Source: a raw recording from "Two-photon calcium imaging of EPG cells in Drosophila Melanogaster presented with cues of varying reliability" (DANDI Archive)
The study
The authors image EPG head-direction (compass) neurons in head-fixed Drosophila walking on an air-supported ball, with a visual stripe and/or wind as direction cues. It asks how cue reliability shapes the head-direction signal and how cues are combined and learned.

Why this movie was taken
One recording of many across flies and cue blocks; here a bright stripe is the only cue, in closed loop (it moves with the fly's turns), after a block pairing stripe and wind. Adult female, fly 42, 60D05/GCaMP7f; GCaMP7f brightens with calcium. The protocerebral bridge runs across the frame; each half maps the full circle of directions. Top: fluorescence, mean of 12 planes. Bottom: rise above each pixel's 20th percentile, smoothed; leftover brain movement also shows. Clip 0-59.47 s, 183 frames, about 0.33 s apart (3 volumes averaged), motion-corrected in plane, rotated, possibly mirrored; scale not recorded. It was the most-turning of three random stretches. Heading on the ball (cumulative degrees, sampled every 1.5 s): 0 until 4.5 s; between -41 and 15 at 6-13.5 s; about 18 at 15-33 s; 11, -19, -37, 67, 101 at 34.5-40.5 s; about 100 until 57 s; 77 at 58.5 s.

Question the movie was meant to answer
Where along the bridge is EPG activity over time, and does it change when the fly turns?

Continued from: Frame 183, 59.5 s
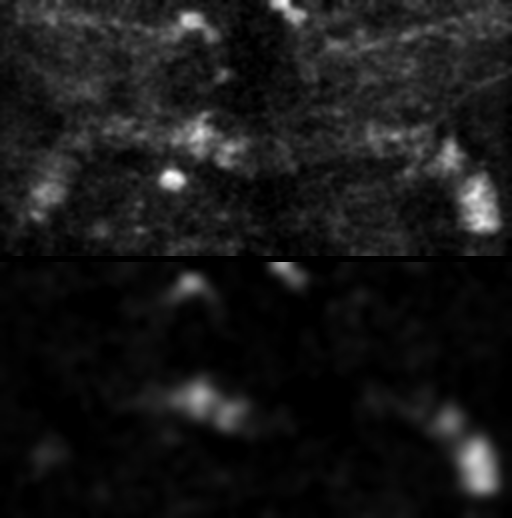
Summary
EPG neurons form a ring in which one group stays active, and the bridge shows that bump twice. In other work, recurrent excitation and Δ7-linked inhibition sustain the bump, PEN neurons turn it, and visual input anchors it. Here the bump held until 4.9 s, extended away from the join of the map at about 6 s, then crossed it twice and returned each time (9.5-12 s). It extended away again at 13.1-13.7 s, came back quickly, drifted until about 19 s and straddled the join until 34.6 s. It shifted away as heading fell (35-38 s), then reversed and crossed as heading rose (38-39.5 s). At 40.2 s calcium spread over most of the bridge. The pre-turn group then faded by 42.2 s, and the group recruited by the turn held until about 58 s, slowly narrowing, before shifting back toward the join.

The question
Largely answered. EPG activity sits at matching places in both halves. It is at one outer end and the other half's inner glomeruli at 0 s, around the join from about 18 to 34 s, and at the opposite outer end with its inner partner after 42 s. It changes with turning, in one consistent direction. Both copies moved one way as heading fell (about 6 s, 12-13.5 s, 35-38 s and 58-59 s) and the opposite way as it rose (9-10.5 s, 13.5-15 s and 38-40 s). They mostly held when heading was steady. Bump position follows the heading samples closely (correlation about 0.95 in each half over the clip, about 0.8 in the first 30 s). The brief reversals at 9.5-11 s fall between samples 1.5 s apart. The movie cannot separate PEN drive from the moving stripe.

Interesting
First, the bump drifted by less than a glomerulus over seconds while heading was steady, forward at 15-19 s and back toward the join at about 42-52 s. The network may have been settling onto the stripe, or drifting by itself. The drift is fairly clear, its cause uncertain. Repeating it with full-rate heading, in darkness and with a stripe, would separate these.

Second, activity spread across the bridge at 40.2 s after the largest turn, and the old group briefly rebrightened before losing. Inhibition may briefly fail to enforce one bump, or an unsampled swing may be smeared. I am moderately sure of the spread, not the mechanism. Unaveraged imaging, then silencing Δ7 neurons, would test it.

Third, total bridge calcium rose when the fly turned (near 6, 35 and 39.5 s) and declined over several seconds of stillness. In other work EPG bump intensity, but not width, rises with turning speed [PMC5440168]; here the bump also widened at 6 s and stayed broad through the hold from 42 to 58 s. The slow decline may reflect falling PEN input or arousal. The rise is fairly clear, and two other flies in this dataset also show more bridge calcium during turning; slight depth movement may distort the widths. Many turns measured with a calcium-independent reference marker would test it.

